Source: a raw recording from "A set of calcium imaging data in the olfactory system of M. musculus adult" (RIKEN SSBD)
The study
In vivo two-photon GCaMP imaging of sensory neurons, their axon terminals in glomeruli, and mitral/tufted cells, comparing activity during nasal airflow and during odors at several dilutions. No stimulus or breathing traces are supplied.

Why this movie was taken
It is one trial of a concentration series that includes a blank and octylamine at 1:100, 1:300, 1:900 and 1:8100. This trial is octylamine 1:900 (read from the file label) in a living, tracheotomized mouse under artificial sniffing, one cycle per 0.6 s (inferred). GCaMP3 reports calcium in mitral/tufted cells, inferred to be dendrites in glomeruli; no structure is labelled. Both panels show the same 509 x 24 µm strip, 0.66 µm per pixel. Top: gray fluorescence. Bottom: dF/F against the mean of 48-53 s: black no change, red +30%, yellow +80%, white +150% or more, blue -25%, cyan -50%. There are 207 frames, 0.106 s apart, each the mean of 3 scans, covering 48.0 to 69.8 s of a 73 s recording. Odor onset is not recorded; about 55 s is inferred from other sampled trials too. Spatial blur limits fine detail, detector offset is not subtracted, and motion and bleaching are uncorrected.

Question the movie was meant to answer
Does fluorescence along the strip change around the presumed odor period, and if so where, when, in which direction, and with any relation to the sniff cycle?

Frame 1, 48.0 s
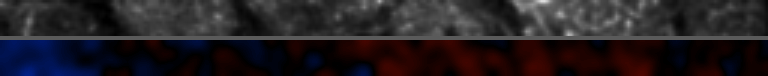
Mitral and tufted cells, the output neurons of the olfactory bulb, each send an apical dendrite into a glomerulus, where it branches into a tuft and receives glutamate from sensory axons that share one odorant receptor. Periglomerular and short-axon cells shape that input and can suppress it. GCaMP3 brightens as calcium enters the tufts during synaptic drive and spiking, but it lags and smooths the electrical activity. In this strip, roughly five or six textured, fluorescent territories separated by dark gaps are probably neighbouring glomeruli, the fine bright threads and rings being dendrites, with vessels or unlabelled tissue between them.

Artificial sniffing pulls air through the nose every 0.6 s, and in other work airflow alone drives sensory neurons, partly mechanically (PMC7378796). The experiment asks what dilute octylamine, an amine, adds to that rhythm.

The bulb is now in its pre-odor state, and its glomeruli are not uniform: the territory at one end sits about 5-10% below its own baseline mean, while those from the middle toward the other end are slightly (up to about 5%) above theirs. This frame lies inside the baseline window, so the low end probably reflects an airflow-linked trough or slow spontaneous fluctuation, though tissue motion could contribute. One frame cannot show phase.

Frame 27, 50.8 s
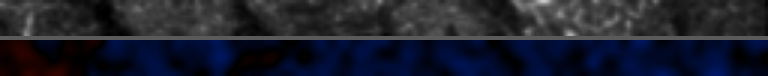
The mitral/tufted tufts are probably being driven rhythmically by airflow, before the presumed odor. Nearly all territories swing together with a period of 0.60 s, matching the inferred sniff, from troughs about 5-14% below baseline to peaks about 5-12% above it. This favors a sniff-linked trough over slow drift for the first frame's low end, and 48.0 and 49.8 s, three cycles apart, do share the same mixed pattern.

The end territory lags the others by about 0.1 s: it is low when the middle is already up, and slightly above baseline when the others are down, as at 50.8 s. Glomeruli receiving different receptor inputs, with different local inhibition, could peak at different phases.

The dendritic texture holds its position to well under a micrometre, arguing against large sideways motion. A 0.6 s swing is also within reach of GCaMP3, which releases calcium in vitro with a half-time of about 0.13 s at 37 °C (PMC4630588). Some dark gaps swing faintly too, so axial movement or out-of-focus light may contribute.

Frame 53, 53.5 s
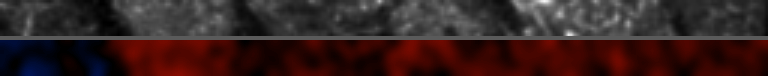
The mitral/tufted tufts keep cycling with what is probably the airflow rhythm, with no sign yet of an added odor response. Every 0.6 s most territories rise to about 5-12% above baseline (51.2, 51.7, 52.3, 52.9 and 53.5 s) and fall to about 5-12% below it in between. These swings are no larger than earlier ones and build no sustained rise.

The full sequence supports the end territory's lag. It is still near or below baseline while its neighbours are up at 51.7 and 53.5 s, and peaks one frame after them in most cycles. The delay is close to 0.1 s, perhaps from later receptor input or different local inhibition.

At 53.5 s the switch between phases falls at the gap separating two putative glomeruli, which favors glomerulus-specific drive over uniform tissue motion, though axial movement could still contribute.

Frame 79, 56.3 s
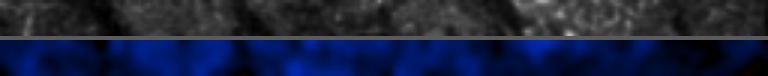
The mitral/tufted tufts are probably still following airflow, and no added octylamine response is apparent about 1.3 s after the presumed onset. Nearly all territories fall roughly 5-12% below baseline at 53.9, 54.5 and 56.3 s, times that share one position in a 0.6 s cycle. The peaks between them do not grow either. They slip slightly in the brightest territory, from about +8% to +4%, and in a middle one, from +5% to about +2%, which slow bleaching could explain. Since 55 s is only an inferred onset, this need not mean a slow response: the odor may not have arrived.

The end territory keeps its lag: slightly above baseline as others dip at 54.9 s, and below it while several are up at 55.8 s.

The end territory's dendrite-like thread dims more than its surroundings for about 2 s around 54 s, rather than once per sniff. A slow focus shift or a local change in that dendrite could do this, and it is a caution for small changes in this territory.

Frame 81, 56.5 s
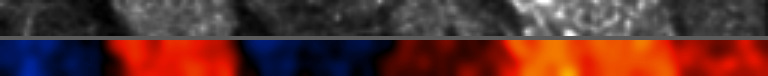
Mitral/tufted tufts in selected glomeruli now show a sudden added response, probably to octylamine. From a shared trough at 56.3 s, GCaMP3 in the brightest territory is at +20% and in the one next to the lagging end at +9% only 0.1 s later. By 56.5 s they reach about +44% and +29%, and the far-end territory +22%. Before this, those three peaked at about +7%, +10% and +5%, so airflow alone no longer explains any of the three. The rise starts about 1.4 s after the inferred 55 s, but other trials of the series start up to about 1.3 s apart, so this is probably delivery timing rather than a neural latency.

Sensory axons whose receptors bind the odor probably release more glutamate here, timed by the sniff. The steps fall at the gaps between putative glomeruli while the dendritic texture stays put, so uniform motion fits poorly.

The territory beside the brightest is only about +10% at 56.5 s and still climbing, so it is a little later. The lagging end is low, as expected. A middle territory stays near -5%, although it was at +5% at the same phase at 53.5 s. Inhibition, weaker input or a delayed phase could explain this.

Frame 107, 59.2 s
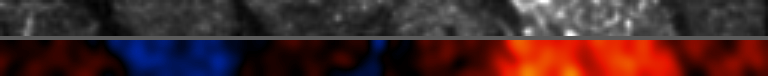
The probable octylamine response is now strong in several mitral/tufted tufts, each with its own time course. The brightest glomerulus peaks on only its second odor sniff, near +73% at 57.1 s. It then declines slowly, with peaks of +67% at 58.3 s and +64% at 58.9 s, while its troughs stay at +34-45%. Repeated input probably outpaces calcium clearance, so GCaMP3 accumulates, while adaptation begins early. The far-end territory stays raised too, at about +13-30%.

The glomerulus next to the lagging end also peaks at 57.1 s, at +43%, but each following sniff adds less: +31, +22, then +16%, and its troughs sink below baseline from 58.6 s. The territory beside the brightest reaches +30% by 56.7 s, one frame after the others, holds +23-33% with little sniff modulation until 57.8 s, then fades to about +6-19%.

The middle territory stays damped near baseline until about 58 s, then begins its own rise, with peaks of +10% and +14% at 58.4-59.0 s against about +5% before odor. It is therefore recruited late, not simply inhibited. The lagging end rises slightly as well. In the series' blank trial, the territory beside the brightest rises about as much, so that rise cannot be credited to octylamine.

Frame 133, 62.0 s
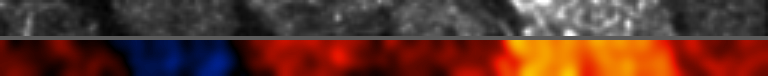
Mitral/tufted tufts in the brightest glomerulus hold a raised calcium level that sniffing still modulates, with peaks of about +54-59% and troughs slipping from +34% to +29%. Input and calcium clearance are close to balance, but the slow slide from the early maximum suggests modest adaptation.

The glomerulus beside the lagging end has turned from transient excitation to suppression. Its peaks fall sniff by sniff from +11% to about -1%, and its troughs from about -10% to -16 to -18%, where before odor it swung between about +10% and -11%. The whole waveform sinks while the rhythm survives. Local periglomerular or short-axon inhibition could do this, but so could reduced sensory input: imaging of glutamate onto mitral/tufted tufts found that most suppression came with less glutamate (PMC8059884).

The middle territory is now clearly excited, with peaks near +20% at 60.2-61.3 s, about four times its pre-odor peaks, and troughs just above baseline. This is a slow, facilitating response rather than the end of a damping. The end territory is raised too, peaking at +11-17%, still about 0.1 s after its neighbour.

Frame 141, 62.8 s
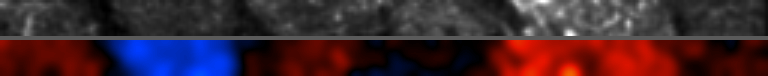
Mitral/tufted tufts still follow airflow while octylamine probably holds glomeruli at different set points. In this sniff most tufts reach a minimum near 62.3 s, peak by 62.5 s and fall again by 62.8 s. The brightest glomerulus swings between about +27% and +53%, never returning to baseline.

The suppressed glomerulus keeps the same rhythm, from roughly -19% up to only -2%, then down to -20%. Before odor it ran from about -11% to +10%, so its whole waveform has shifted down, the peaks by more than the troughs. That fits reduced sniff-driven input, through local inhibition or weaker sensory release, without silencing.

The lagging end glomerulus jumps to +25% at 62.6 s, 0.1 s after its neighbours. This is about twice its recent peaks of +8-17%, a single-cycle event roughly 6 s after the response began. The middle glomerulus also peaks high, at +23%. A switch in the odor stream or airflow at the end of a 6 s stimulus could cause such a pulse, though no valve record confirms it.

The brightest peak is well below the +73% at 57.1 s, suggesting modest adaptation, though bleaching could contribute.

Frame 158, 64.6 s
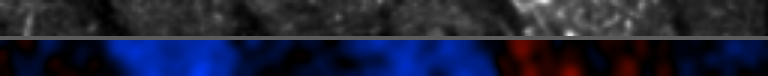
Mitral/tufted tufts begin to lose the octylamine response, but not all at once. In the brightest glomerulus peak calcium steps down from about +45% at 63.0 s to +36% and +30%, and its troughs sink from +22% to about +3% by 64.6 s, as clearance outpaces weakening input. The far-end and brightest-adjacent glomeruli fade alongside; the latter drops below baseline, to about -13%.

The middle glomerulus instead reaches its highest peak, about +30% at 63.1 s, before falling to +21% and +13%. The suppressed one is deepest at the same stage: about -11% at its 63.0 s peak and -24% in the 63.5 s trough. It then reverses, with peaks of -5% and +5% and troughs rising to -16%.

A late burst in one glomerulus beside maximal suppression in another, just as the strongest excitation starts to fade, is what an odor-offset transition might look like; juxtaglomerular neurons with offset responses are known (PMC3578271). The offset itself was not recorded. Bleaching or uniform motion could not readily produce these opposed trends.

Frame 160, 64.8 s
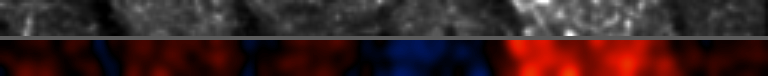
Mitral/tufted tufts are entering a new sniff cycle, and its rise probably continues the slow return from the octylamine response. Calcium in the brightest and far-end glomeruli begins rising at 64.7 s, while the lagging end dips slightly to about -3%, as its delay predicts. By 64.8 s, most tufts are up together. The formerly suppressed glomerulus climbs from about -16% through -10% to +6%, much like its previous positive peak, so whatever held it down has probably relaxed.

The brightest glomerulus reaches only about +22%, below its +30% peak at 64.3 s, consistent with declining input. However, this sample may just precede its maximum.

The brightest-adjacent glomerulus rises in step, from about -13% to -4%, but from so low a level that it stays below baseline. Its airflow drive therefore persists on a depressed footing. Having been excited earlier, it may now be adapted or inhibited. Uniform bleaching or motion fits poorly with such selectivity.

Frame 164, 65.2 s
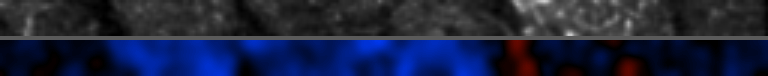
Mitral/tufted tufts complete another sniff cycle, and the brightest glomerulus has now largely lost its octylamine response. Its calcium peaks at 64.9 s, near +25% with spots above +35%, then falls steadily to about baseline by 65.2 s. The 64.8 s value was +22%, so sampling just before the maximum hid little, and this peak is still below the previous one. Clearance now empties most of the tuft between inputs, though the trough remains above the -10% seen before odor; a few dendritic spots and one edge stay slightly raised.

The formerly suppressed glomerulus peaks near +9%, then drops to about -14%, so its full airflow swing of about 20% is restored. The lagging end is still slightly positive at 65.1 s after that neighbour has fallen, repeating its delay.

The brightest-adjacent glomerulus peaks early, at about -4% at 64.8 s, and is sinking to -15% while others are still near their maximum. That rules out a late rise and favors depressed, early-ending drive through adaptation or inhibition, although bleaching may lower its baseline. The shared fall over 0.3 s is within GCaMP3's off-rate, so movement is not needed to explain its speed.

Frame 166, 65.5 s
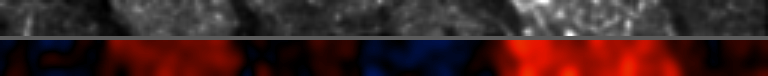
Mitral/tufted tufts rise on a new sniff cycle, and the brightest glomerulus no longer loses peak height. Its calcium climbs from about baseline at 65.2 s to +10% and then +24%, matching the last peak. Its rhythmic drive therefore persists after the sustained response drains, probably mostly airflow with perhaps some residual octylamine input. Both its peak and its trough still sit above the pre-odor +7% and -10%.

The formerly suppressed glomerulus rises in step with it, from about -14% to +13%. This is above its last peak of +9% and at or slightly above its usual pre-odor peak of about +10%, so its suppression has lifted.

The lagging end dips to about -5% at 65.4 s while the others are rising, then returns to baseline, keeping its delay. The brightest-adjacent glomerulus rises on time but only from about -14% to -2%. Its swing is nearly of normal size but lies lower than before odor, so a lowered baseline from adaptation, lingering inhibition or bleaching fits better than a weakened sniff response.

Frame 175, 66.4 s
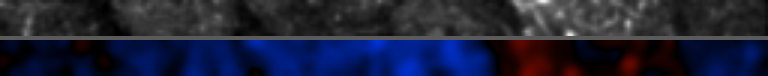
Mitral/tufted tufts have settled into a regular airflow cycle, but their set points still differ from the pre-odor state. Calcium in the brightest glomerulus peaks near +24% at 65.5 s and +29% at 66.1 s, one sniff apart, and falls only to +1-3% at 65.9 and 66.4 s. Its decline has ended. Before odor its troughs reached about -10%, so residual octylamine input, slow calcium clearance or a raised resting level probably still holds it up.

The formerly suppressed glomerulus swings from about -8% up to +17% at 66.1 s, above the +13% of the previous sniff and now clearly above its pre-odor +10%. It is overshooting rather than merely recovering. The lagging end peaks at about +10% at 66.2 s while that neighbour starts to fall, then drops with the rest.

The middle and brightest-adjacent glomeruli reach only about -1% at 66.1 s and dip to -9 to -15%. Both peaks and troughs are lower than before odor, the peaks somewhat more, so weaker drive through adaptation or lingering inhibition may combine with bleaching.

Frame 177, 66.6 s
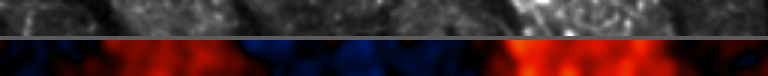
Mitral/tufted tufts take up another airflow-timed input. From about +3% at 66.4 s, calcium in the brightest glomerulus rises to +7% and then jumps to +25% at 66.6 s, with a maximum perhaps still to come. Its edge and a few dendritic spots stand 5-10% above the ring-like interior, in the trough and on the rise alike. They keep a higher level rather than responding earlier. Those dendrites may retain more calcium or receive stronger input, though blur prevents assigning this to particular cells.

The formerly suppressed glomerulus climbs from about -7% to +16%, again above its pre-odor peak. The lagging end dips to about -5% at 66.5 s as the others rise, keeping its delay.

The middle and brightest-adjacent glomeruli rise on time but only to -2 or -3%, and the far end reaches about +2%. Weakened drive or a lowered resting level still fits, with bleaching a possible contributor. The fast common rise could include some axial movement, but its unequal size follows glomerular borders.

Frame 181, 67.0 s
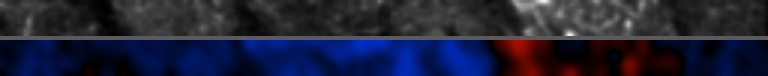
Mitral/tufted tufts finish one more airflow cycle, and most of the calcium from this sniff is gone within about 0.3 s. In the brightest glomerulus GCaMP3 peaks at 66.7 s, near +31%, so the 66.6 s frame was just short of maximum. It then falls to about +4% by 67.0 s. One edge and a spot stay about 7-14% raised, perhaps reflecting slower clearance or residual input. Its last three peaks, about +24, +29 and +31%, are growing, so this is no longer a fading response.

The formerly suppressed glomerulus peaks at about +19% and sinks only to -7%, continuing its climb above pre-odor levels. The lagging end reaches about +7% at 66.8 s, holding as that neighbour begins to fall, then drops with it.

The middle and brightest-adjacent glomeruli peak near -2% before falling to about -10 to -14%, and in the latter the decline begins while the brightest is still rising. An early-ending drive, perhaps truncated by inhibition, could explain this. The shared fall is compatible with GCaMP3's kinetics, though axial movement may still add to it.

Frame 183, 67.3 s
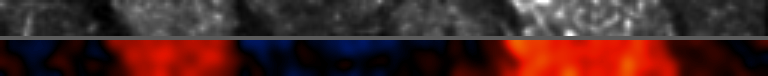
Mitral/tufted tufts are driven into another airflow cycle, and the formerly suppressed glomerulus now peaks at about twice its pre-odor height. Its GCaMP3 signal climbs from about -7% to +7% at 67.2 s and +22% at 67.3 s, against usual peaks of +10% before odor. Its suppression has been replaced by an overshoot, its peaks having risen sniff by sniff since 65 s. Rebound after inhibition, or sensory input recovering beyond its resting level, could do this.

The brightest glomerulus reaches about +32%, with one edge and a few spots near +35-40%, slightly more than in recent cycles. That edge stays above the ring-like interior throughout the rise.

The lagging end is still low at 67.2 s and about at baseline at 67.3 s, keeping its delay. The middle and brightest-adjacent glomeruli rise from about -10 to -12% to about baseline, still low. Because most tufts gained a little together, a stronger sniff or axial movement could contribute. The sustained gain confined to two glomeruli favors a local change.

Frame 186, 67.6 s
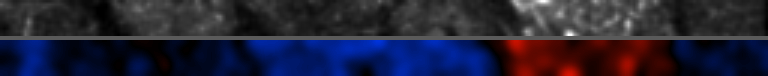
Mitral/tufted tufts now clear the calcium from this airflow cycle, and the formerly suppressed glomerulus shows that its enlarged peak was no single-frame spike. It holds about +20% at 67.4 s after reaching +22%, then drops to +9% and to about -3% by 67.6 s.

The brightest glomerulus likewise stays near +31% at 67.4 s before falling to about +10%. Its ring-like interior comes down to about +7%, while one edge and a few dendritic spots keep about +11-15%, again suggesting slower local clearance or residual input.

The brightest-adjacent glomerulus is already sinking at 67.4 s and reaches about -12%, as does the middle one at -11%, repeating their weak drive. The lagging end keeps its delay but gains little: it peaks at only about +2% at 67.4 s, one frame after its neighbour, then falls below baseline while that neighbour is still raised. Its input was probably weaker this cycle.

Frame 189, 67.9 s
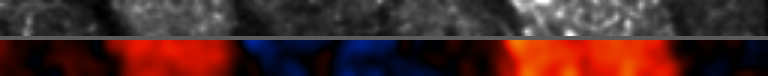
Mitral/tufted tufts take up the next airflow cycle, and the formerly suppressed glomerulus again peaks far above its pre-odor height. From about -4% at 67.7 s it climbs to +12% and then +24%, slightly above 67.3 s. Its overshoot therefore lasts beyond one sniff.

The brightest glomerulus troughs near +6% at 67.7 s, then rises through +23% to +35%. Its peaks have crept up over five sniffs, from about +24% at 65.5 s, and its troughs from about zero. Fading odor alone would not do this; stronger airflow drive, relaxing inhibition or a slow rise in resting calcium could.

The middle glomerulus stays about 5% below baseline, and the brightest-adjacent and far-end ones reach only about baseline. Uniform motion would not confine the gain this way, though axial movement may add to the fast rise. The lagging end is still below baseline at 67.8 s and about +4% at 67.9 s, consistent with its delay.

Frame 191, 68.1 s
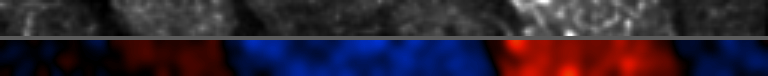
Mitral/tufted tufts clear calcium after this sniff, confirming that the last frame sat near the peak and that the brightest glomerulus topped out at about +35%. It eases to +29% at 68.0 s, then +18%, with one edge and a few dendritic spots near +22%, again fitting slower local clearance or residual input.

The formerly suppressed glomerulus falls from +24% to +16% and then +5%. That is much like its previous decline, so its enlarged cycle has now repeated.

The lagging end still holds, at about +5%, at 68.0 s while that neighbour is falling, then returns to around baseline. Its delay persists and this peak is larger than the previous one.

The middle and brightest-adjacent glomeruli drop to about -10% without a clear positive peak, so their weak drive persists. Axial movement may speed the shared fall but does not explain the staggered timing.

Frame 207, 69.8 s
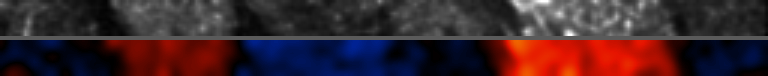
Mitral/tufted tufts end the record in a repeating airflow cycle, but the glomeruli that responded have not returned to their pre-odor state. Samples two sniffs apart nearly match: at 68.6 and 69.8 s the brightest glomerulus is near +27% and the formerly suppressed one near +13%, and at 68.1 and 69.3 s both are lower.

The formerly suppressed glomerulus peaks at +21-22% at 68.5, 69.1 and 69.7 s, with troughs near -5%, against about +10% and -11% before odor. Its overshoot has levelled off. The brightest peaks at +33-36% and its troughs have risen to about +7-10%. In the series' blank trial neither glomerulus gains late, while the 1:300 and 1:8100 trials show it in both, so a post-odor after-effect is more likely than plain focus drift. Whether it is rebound excitation, residual odor or raised resting calcium remains open.

The brightest-adjacent glomerulus edges to about +4% at its peaks, hinting at some recovery, whereas the middle one keeps sinking, from about -5 to -6% at its peaks to -14% in its last trough. Adaptation and bleaching cannot be separated there. The lagging end is still low at 69.0 s as its neighbour rises, keeping its delay.

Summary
Mitral/tufted cells receive glomerular input from sensory axons, while local interneurons can restrain it. GCaMP3 reports the resulting calcium with some lag. From 48 to 56.3 s, tufts in all putative glomeruli rose and fell together by only about ±5-12%, every 0.60 s; one end glomerulus lagged by about 0.1 s. From 56.4 s responses diverged. The brightest glomerulus peaked at +73% by 57.1 s, then slid slowly to peaks of about +55% while sniffing still modulated it. The glomerulus next to the lagging end peaked at +43% at 57.1 s, fell with each sniff, and sank below its pre-odor swing, deepest at -24% at 63.5 s. The brightest-adjacent and far-end ones were raised from the start and faded. A middle one was recruited late, from about 58.4 s, and peaked last, at +30% at 63.1 s. The lagging end rose slightly, with a single-cycle +25% peak at 62.6 s. From 63 s the responses drained, the brightest reaching baseline at 65.2 s. The suppressed glomerulus then overshot to peaks of +21-24%, twice its pre-odor height, the brightest crept back to +35%, and the middle one ended low.

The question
Yes, in part. Fluorescence changes from 56.4 to about 65 s, in both directions and by glomerulus: early excitation in the brightest, its two neighbours and the one that is later suppressed; suppression near the lagging end (59-64 s); late excitation in the middle (58.4-64 s). All ride on a 0.60 s cycle present before and after. Opposite changes with borders at glomerular gaps, and lateral shifts well under a micrometre, argue against bleaching or uniform motion. Attribution to octylamine varies. In the blank trial, several glomeruli also brighten from about 56 to 62 s, the brightest by about 20% and its inner neighbour by about as much as here. That part may be airflow, valve or residual odor. The blank shows neither the larger excitation of the brightest nor the early excitation, suppression and overshoot of the other glomerulus. The series also shows no simple dose order; 1:8100 gives larger responses in several glomeruli than 1:900. Non-monotonic mitral/tufted responses are known (PMC11908152), but trial order and delivery could contribute. Odor timing and breathing were not recorded, and response onset differs between trials by over 1 s.

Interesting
1. One glomerulus goes from excitation to suppression to overshoot. The 1:300 and 1:8100 trials repeat the sequence and the blank lacks it. Local inhibition followed by rebound is possible, but so is suppressed sensory input, since suppressed tufts usually show less glutamate (PMC8059884) and odors can antagonize receptors when other ligands are present (PMC7335155). Confidence is high for the pattern, low for mechanism. Image sensory terminals or glutamate alongside tufts, and block GABA receptors locally.

2. The middle glomerulus responds late and is largest just as the main response begins to fade. In the 1:100 and 1:300 trials it also bursts near the presumed offset, about 6 s after onset. An offset response or release from inhibition could do this. Confidence is moderate. Record the valve and vary stimulus length.

3. The end glomerulus lags by 0.05-0.1 s before and after odor, and does so in the blank too, so the lag belongs to airflow drive rather than odor. It could reflect receptor identity or local inhibition. Confidence is high for the lag, low for its cause. Record airflow, image faster, and include a calcium-insensitive fluorophore to exclude movement.

